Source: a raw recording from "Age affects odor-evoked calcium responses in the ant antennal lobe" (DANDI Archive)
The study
The authors image calcium in the antennal lobe of living clonal raider ants (Ooceraea biroi) during odour stimulation, and ask whether odour coding differs between young, nurse-like ants (about two weeks old) and older, forager-like ants (about two months old). The collection covers five general odorants, two alarm pheromones and the paraffin oil solvent, with odours at 3% or 48%.

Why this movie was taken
It is one trial of many, not chosen for what it shows: an 18-day-old worker given 48% ethanol, triggered from 2.4 to 7.4 s. GCaMP6s, in Orco-positive olfactory sensory neurons, reports calcium in their axons in the glomeruli. Right antennal lobe, two-photon; lateral up, anterior right, though the picture may be rotated or mirrored. Top row: mean of 4 planes 25-70 µm deep; bottom: mean of 4 planes 85-130 µm deep; contrast set separately. Left: fluorescence. Right: dF/F against the first 3 volumes (dark grey none, brighter a rise, black a fall). 40 volumes, 1.21 s apart, 0 to 47.18 s; 0.385 µm per pixel. Only 8 of 33 planes are used, so some glomeruli are missed. Planes are aligned in x and y only; depth shifts can cause flicker or mottling, and bleaching slow dimming.

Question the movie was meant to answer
Does calcium in the antennal lobe change around the ethanol stimulus and, if so, where, when and for how long?

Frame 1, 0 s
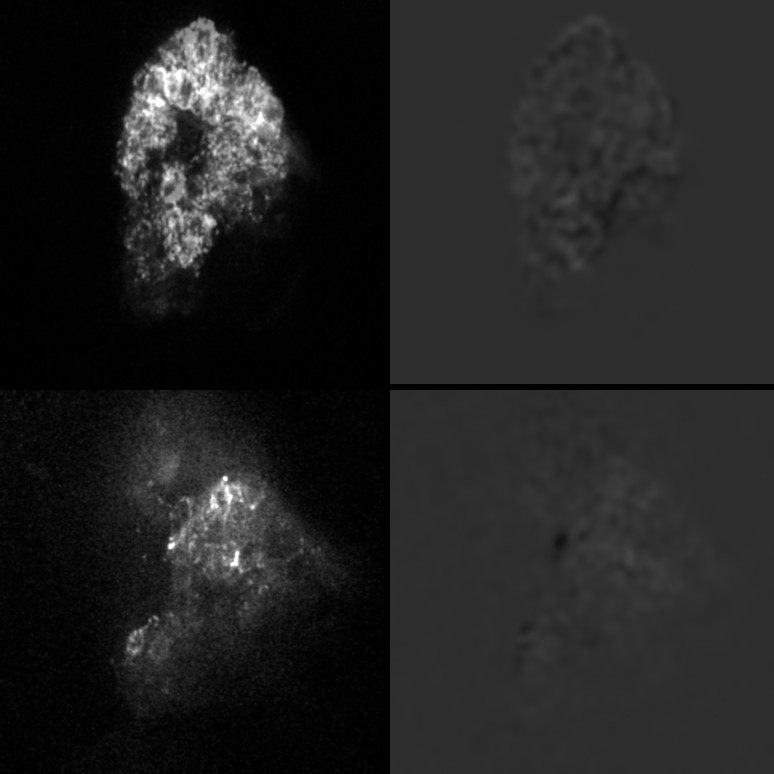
The axon terminals of the ant's olfactory sensory neurons are at rest here, before the odour arrives. These neurons have their cell bodies in the antenna and detect odorants through receptor channels built from a tuning receptor plus the shared co-receptor Orco. In insects generally, neurons with the same receptor converge on one glomerulus, where they synapse onto projection neurons and local interneurons; clonal raider ants have about 500 glomeruli. Spikes reaching the terminals open calcium channels, so GCaMP6s reports the sensory input to each glomerulus, while the unlabelled partner neurons stay invisible. The trial asks which inputs, if any, concentrated ethanol recruits, and for how long.

In the shallower planes, terminals fill a packed shell of glomeruli, some with brighter rims, around an unlabelled core that probably holds interneuron and projection neuron processes. Deeper, labelled terminals form fewer, dimmer clusters, with bright strands and spots that may be axon bundles. This resting brightness combines sensor expression with baseline calcium, so a bright glomerulus is not necessarily an active one. No glomerulus stands out in dF/F, but this volume belongs to its own baseline, so near-zero values are expected; the faint mottling and small dark spots along edges fit slight tissue movement.

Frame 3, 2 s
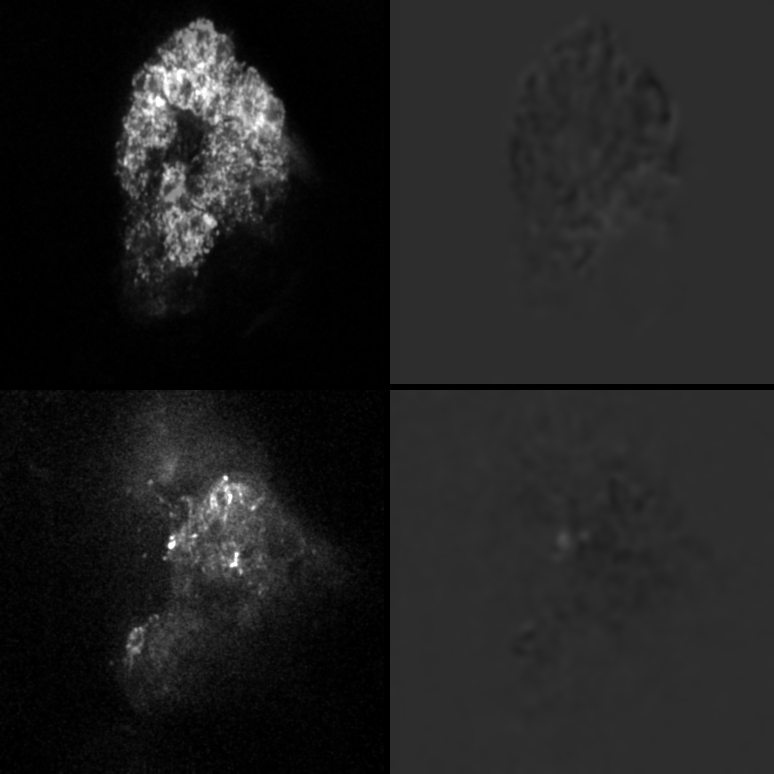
The sensory terminals remain at rest up to the moment the ethanol is triggered: across both depth ranges, no whole glomerulus brightens, so no input channel visibly carries extra calcium. This volume falls almost exactly at the trigger, and vapour must still reach the antenna, enter the sensilla and open receptors before spikes can load the terminals with calcium, so silence here says nothing yet about whether the ant detects ethanol.

In the deeper planes, a bright spot at the edge of the main terminal cluster goes from dark to slightly bright in dF/F, with neighbouring specks becoming clearer. Tissue moving slightly in depth is the likelier cause, though spontaneous activity in a few axons cannot be excluded. The shallower glomeruli turn faintly darker, mostly along one flank, which also fits motion or slight bleaching better than inhibition. All three volumes so far form the baseline, so a dip in one must be balanced by rises in the others.

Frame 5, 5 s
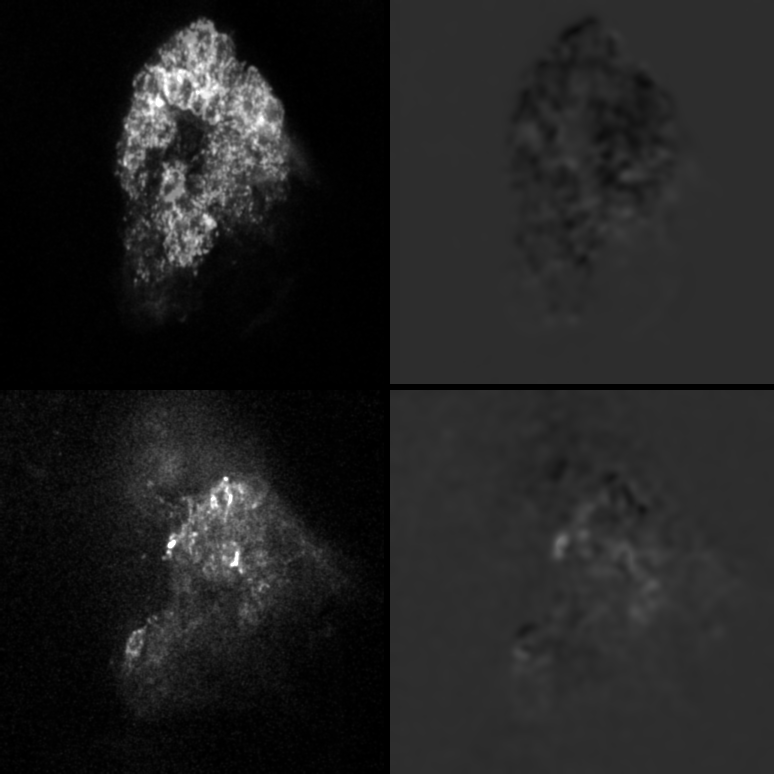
The sensory axons give no clear ethanol response yet, about 2.4 s into the trigger: no shallower glomerulus brightens as a unit. Instead, that shell dims by about 5% in patches, most on one flank, while its glomeruli keep their resting pattern. Ethanol could in principle suppress spontaneous firing, but the dimming is grainy and does not follow glomerular borders, so small tissue shifts, perhaps with bleaching, are likelier.

Deeper down, the posterior spot at the edge of the main cluster jumps at 4 s to about three times its 2 s rise and holds at 5 s. It was already climbing before ethanol could act, and the lateral border and the small separate cluster show dark edges beside bright ones, as displaced tissue would. By 5 s thin strands and a patch on the cluster's anteromedial side also brighten, the patch by about a quarter. This newer rise appears only after the trigger, so calcium entry into a few deep axons remains possible; a response should next fill whole glomeruli, then decay after the odour.

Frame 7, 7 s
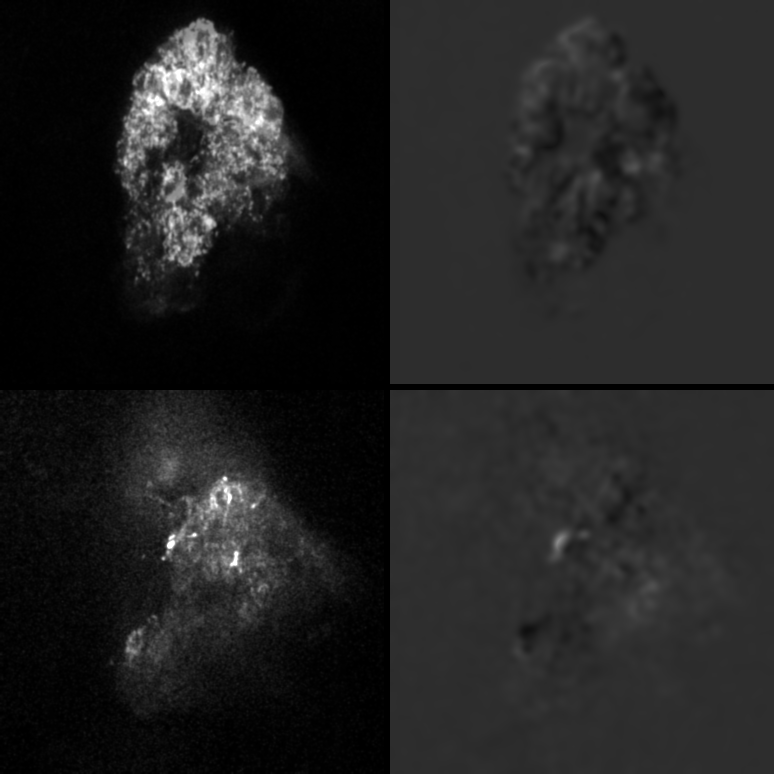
The sensory axons now show the first change that looks like an ethanol response, though a weak one. Between 5 and 6 s the shallower terminals brighten in one volume, and by 7 s the lateral part of the shell has climbed about 10 percentage points, to slightly above baseline. Nearly all of that region rises together while its fine texture stays the same, which fits calcium entering terminals that remain in place better than new tissue moving into view. A delay of 2.4-3.6 s after the trigger is plausible for vapour to reach the antenna and for GCaMP6s to respond. On the anterior flank a compact spot also starts rising at 6 s, from baseline to about 23% by 7 s, making it the best local candidate. Small falls and fan-like streaks elsewhere show that some tissue movement continues, so the response is probable, not certain.

Among the deep terminals, the edge spot sharpens, which fits its earlier drift. The anteromedial patch stays about 20-25% up while the strands around it fade; its timing suits ethanol, but slight movement there is as likely. The small separate cluster dims, probably as it leaves the sampled planes.

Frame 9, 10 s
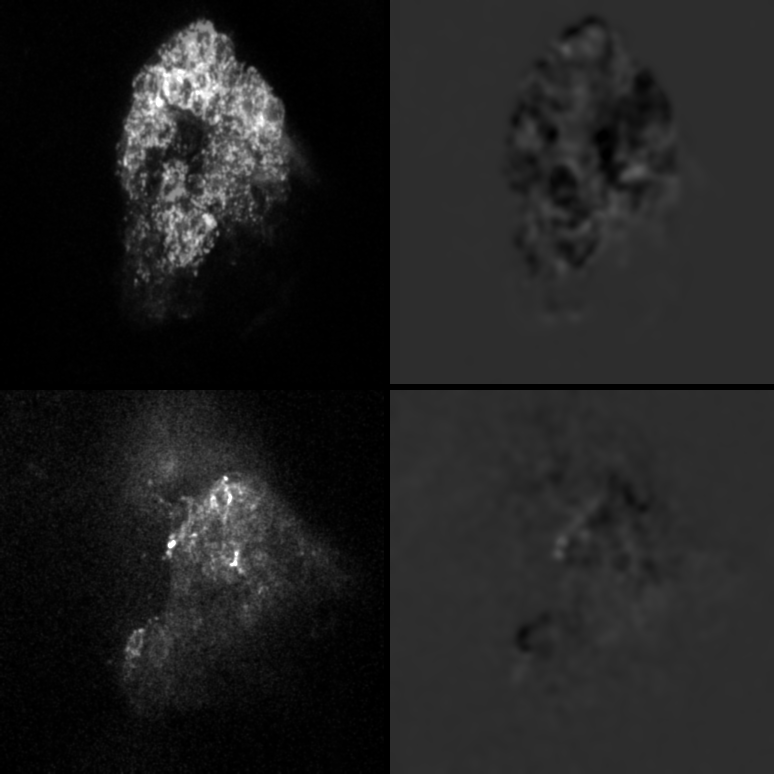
The weak calcium rise in the shallower sensory terminals outlasts the ethanol trigger by about a second and then falls. At 8 s the lateral shell is still about 4% above baseline and the compact anterior spot is at its peak, near 24%, as expected when vapour and GCaMP6s both take a moment to clear. By 10 s the lateral shell has dropped about 5 points and the anterior spot to about 17%, beginning a decline that suits calcium leaving terminals.

Tissue movement adds to this step. Much of the rest of the shell darkens in the same volume, most around the core and on the anterior flank, beside the anterior spot, which now looks like a streak. Glomerular texture there matches the baseline slightly less well than before, so the lobe probably shifts a little in depth; reduced firing after the odour is possible too. The deep edge spot loses half its rise already between 7 and 8 s, while the anteromedial patch holds until 8 s and is almost gone by 10 s. That patch therefore rose and fell around the odour, but a depth shift could produce the same course.

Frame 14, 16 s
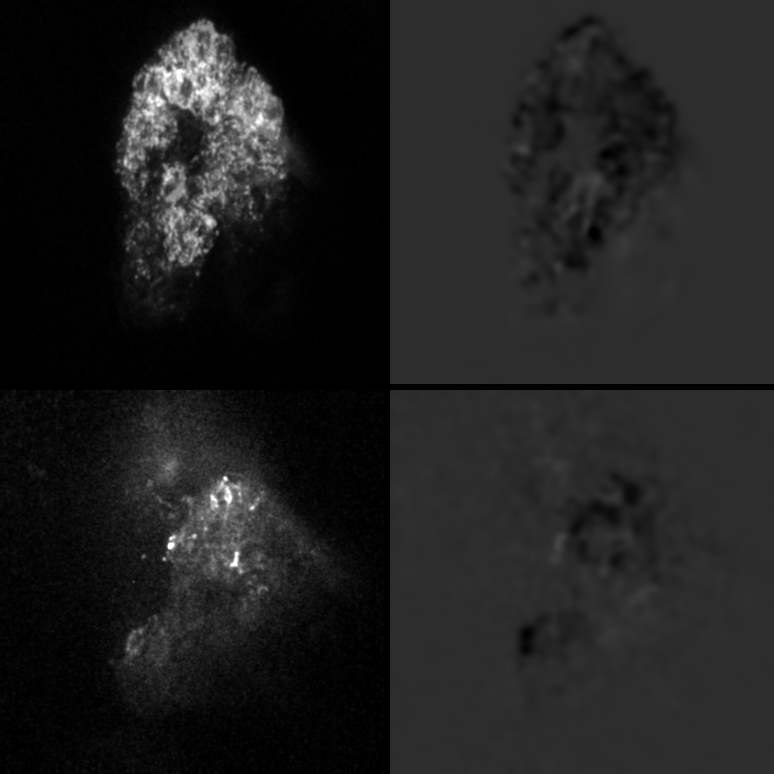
The sensory terminals return to rest after the ethanol, with no second, odour-off response visible up to 16 s. The compact anterior spot declines in steps, from about 10% at 11 s to 4% at 13-15 s, and falls below baseline by 16 s. This smooth decay over several volumes resembles calcium clearing from terminals, although the spot lies at a border that also moves. The lateral shell sinks back to about 5% below baseline, and the whole shell reaches about 9% below, so the rise did not last; bleaching probably contributes to the more even dimming.

Motion still rearranges other parts. By 16 s fan-like streaks beside the core return, resembling those near 6 s and bordered by a dark spot. Calcium decaying in fixed terminals would not restore an earlier pattern like this, whereas tissue moving back towards an earlier position could.

Among the deep terminals, a strand along the main cluster's edge appears at 10 and 12 s but weakens between, and the anteromedial patch flickers back briefly at 12 s, both too erratic for GCaMP6s decay. The main cluster darkens patchily by 16 s, and the small separate cluster stays dim.

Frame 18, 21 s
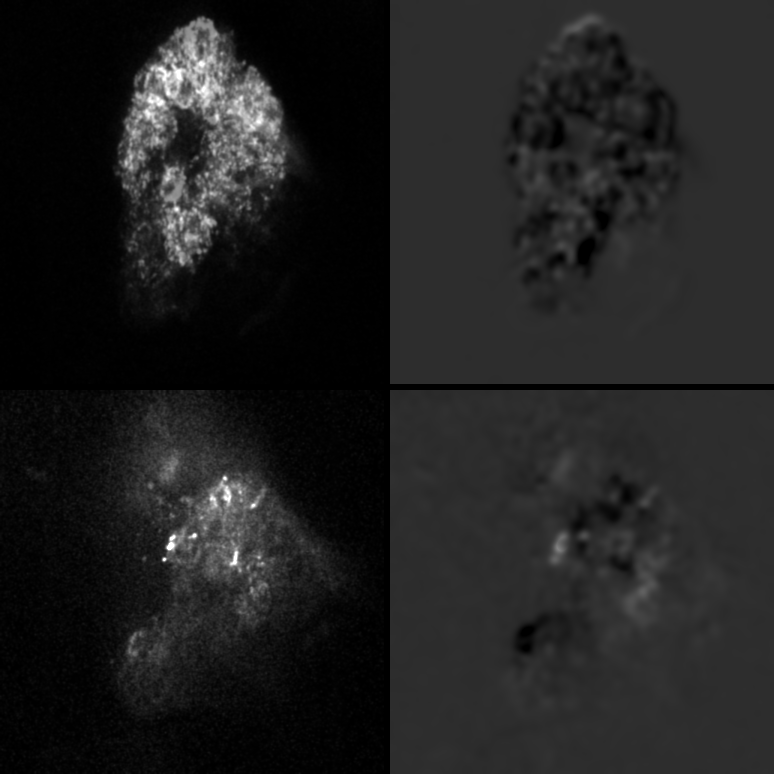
The deep terminals now include the most glomerulus-like rise so far, but its timing and company point to moving tissue rather than a late ethanol response. On the anteromedial side of the main cluster, the patch that was raised during the odour and gone by 11 s returns at 17 s, about 10 s after the trigger ended, and is broader and clearer by 21 s, at about 30% above baseline. Fine texture also becomes more visible there, as if terminals from a neighbouring depth were entering the sampled planes. A return without new odour weakens the case that ethanol drove its first rise; spontaneous activity in that input cannot be excluded.

Between 18 and 19 s several deep structures change together: the posterior edge spot, nearly gone at 18 s, returns strongly, while dark areas spread laterally and in the small separate cluster. The same spot rose before ethanol could act, so its return fits a recurring position better than odour-evoked calcium. Over the same step the shallower shell becomes more mottled and its fine texture departs from the baseline picture for the first time in a lasting way, with a bright crescent at its lateral tip, as a shifted border would produce. No shallower glomerulus fills with calcium.

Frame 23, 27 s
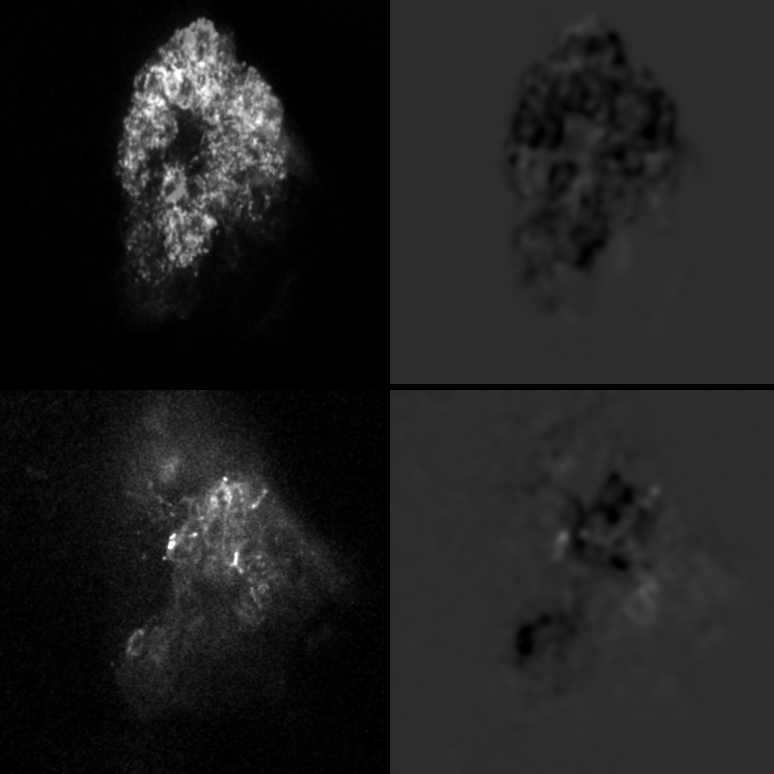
The sensory axons show no renewed ethanol response almost 20 s after the trigger ended, and the anteromedial deep patch now looks even less like one. It holds at 22 s, nearly vanishes within one volume by 23 s, then partly returns and outlines a faint ring by 27 s. A ring fits terminals concentrated at a glomerular rim, so a real glomerulus is probably slipping in and out of the sampled planes. Intermittent spontaneous firing in that input is possible, but other structures change with it: as the patch drops, the lateral part of the main cluster darkens further and the posterior edge spot weakens, while a diffuse patch posterolateral to the cluster, absent at 22 s, reappears and peaks around 24-25 s. Tissue moving in depth explains such opposite changes best.

The shallower terminals stay mottled and below baseline, and the small deep cluster stays dark. This persistent loss suggests that the lobe has not returned to its starting depth, with bleaching perhaps adding to it.

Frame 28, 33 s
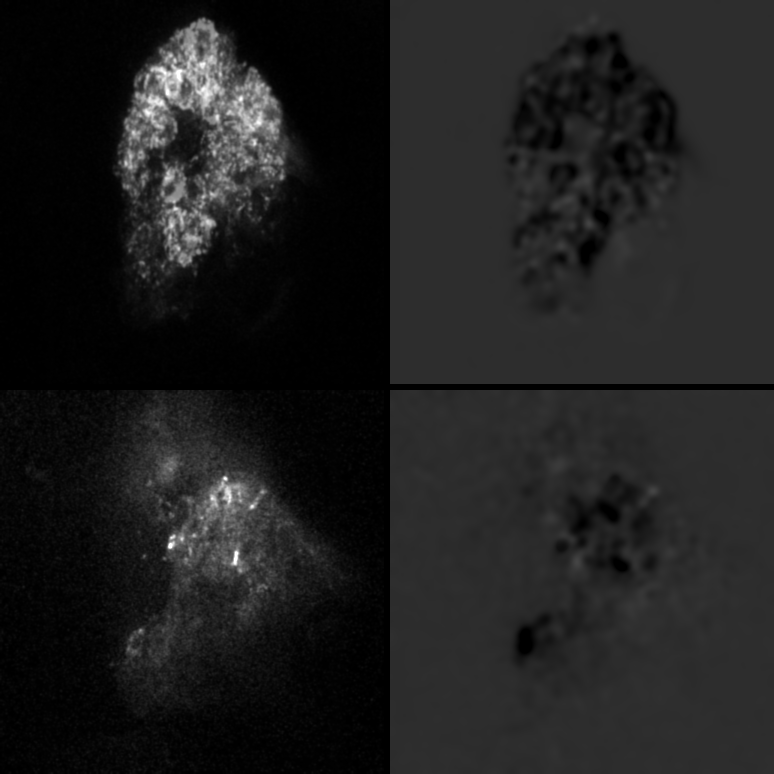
The sensory axons show no new ethanol-linked activity 25 s after the trigger ended, and the glomerulus-like deep rise is now disappearing. The anteromedial patch dips at 28 s, recovers to nearly its 27 s level at 29-30 s, then fades to baseline by 33 s, while its fine texture fades from the fluorescence too. Falling calcium could look like this in one input, but the dip and recovery are uneven, and the posterior edge spot also fades from 28 s and lies below baseline by 30 s. Beside that spot a small new rise begins at about 29 s. Loss at separate sites and gain next to one of them fit terminals shifting through the sampled planes better than the end of an odour response.

The shallower terminals lose a further 3-4% in a single volume at 29 s and stay about 12% below baseline to 33 s, with the deepest loss at the shell's anteromedial edge beside small rises. Bleaching would not act in one step, and this grain is finer than whole glomeruli, so a small depth movement probably added to a lasting offset. The small deep cluster remains dark, consistent with that offset.

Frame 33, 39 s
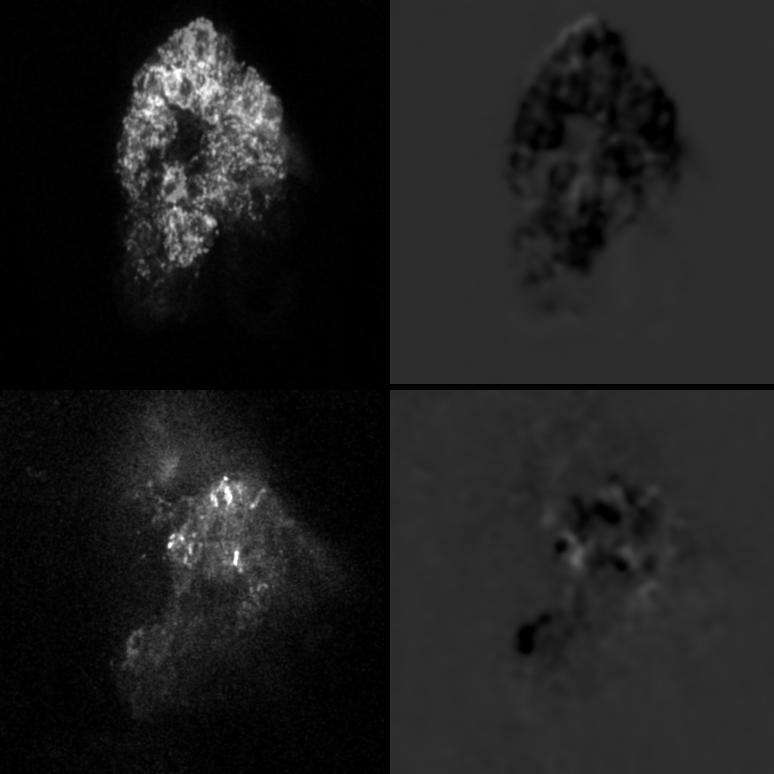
The sensory axons show no renewed response more than 31 s after the trigger ended: no shallower glomerulus fills with calcium, and the deep rises look like terminals moving back into the sampled planes. The anteromedial deep patch, almost gone at 33 s, returns faintly from about 36 s, with its looped texture visible again in the fluorescence. A receptor-driven signal that had decayed should not reappear without new odour, although spontaneous firing in that input remains possible. Near the posterior edge of the main cluster, a growing rise sits directly beside the dark edge spot, a pairing that fits displaced terminals better than local calcium entry.

The shallower shell darkens further overall, most in its medial part, which eases briefly at 38 s. The pale lateral-tip crescent is clear again and the core's outline changes, so a depth offset probably persists, with possible bleaching. The small deep cluster stays dark, so the lobe has not returned to its baseline position.

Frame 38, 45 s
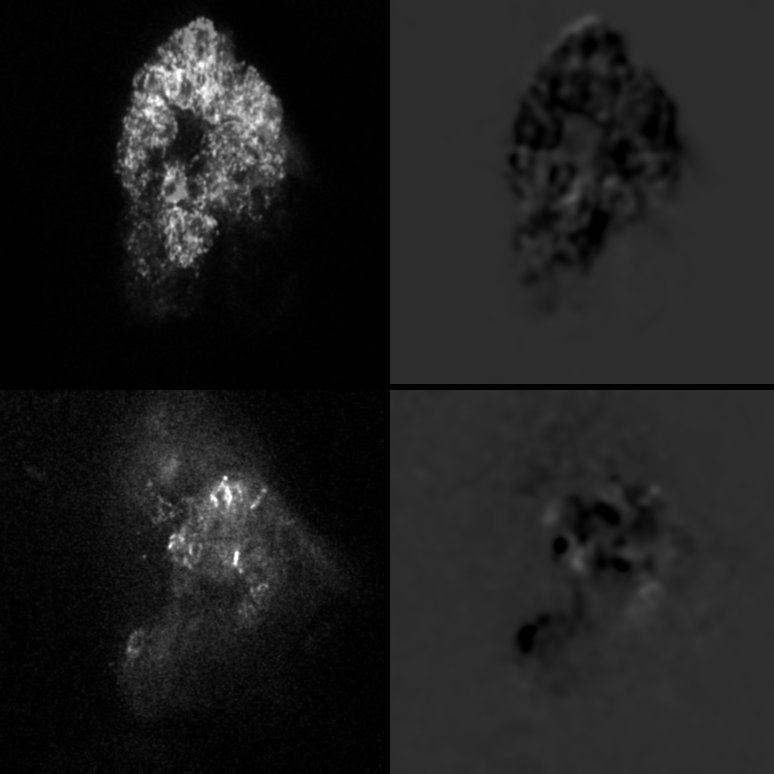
The sensory axons show no renewed ethanol response almost 38 s after the trigger ended, and the changes that remain fit terminals shifting through the sampled planes. In the shallower shell, streaks medial to the core strengthen by 41 s, while the broad loss at the anteromedial edge tightens into a compact dark patch. The streaks weaken over the next two volumes and partly return by 45 s, again with that dark patch. A similar fan-like pattern beside a dark spot appeared near 16 s, so it probably marks a recurring tissue position; calcium in one input would more likely fill a whole glomerulus.

Deeper down, the anteromedial terminals fall to baseline by 40-41 s and recover to about 10% above it by 44-45 s, so weak spontaneous firing there cannot be excluded. The rise beside the dark posterior edge spot stops growing, holds to 44 s and softens at 45 s. The small deep cluster stays dark, and most shallower terminals remain below baseline, consistent with a lasting depth offset, perhaps with bleaching.

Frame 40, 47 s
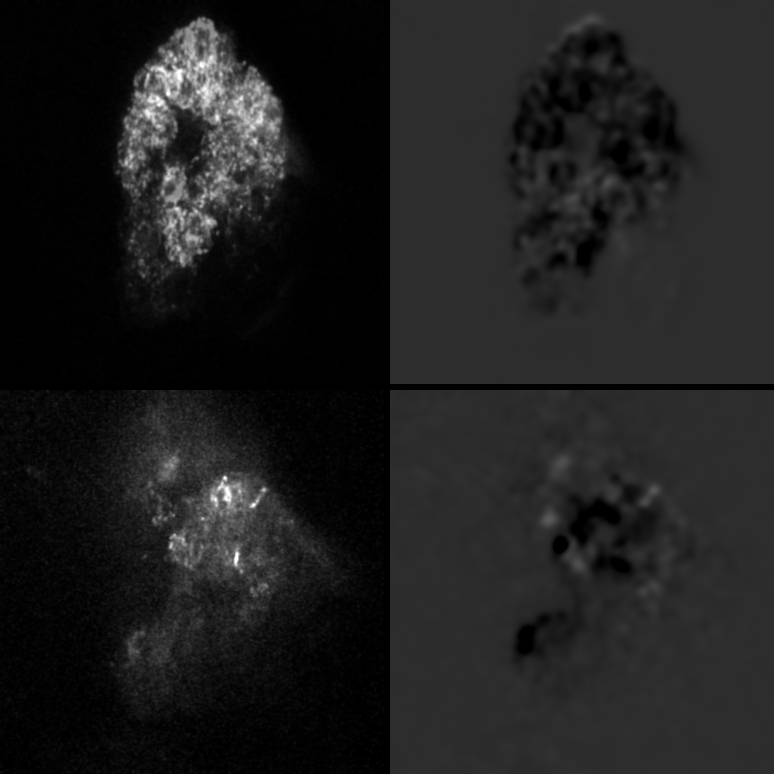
The sensory axons end the trial with no late or lasting ethanol response: almost 40 s after the trigger ended, the only odour-timed signal remains the weak rise at about 6-8 s in the lateral shell and the compact anterior spot.

The last changes again occur at several sites together. Among the deep terminals, a diffuse patch posterolateral to the main cluster brightens over two volumes, as does a strand on its anterolateral edge, while the cluster's lateral part darkens further and the anteromedial patch fades. A similar posterolateral patch came and went near 24-25 s, so tissue returning towards an earlier depth is likelier than new firing, though spontaneous activity cannot be excluded. In the shallower shell, the dark patch at the anteromedial edge moves medially and splits, as displaced borders would.

The small deep cluster never recovers, ending at about half its starting fluorescence, so a depth offset probably persists. Such motion could hide other weak responses, and unsampled glomeruli or Orco-negative neurons may also detect ethanol.

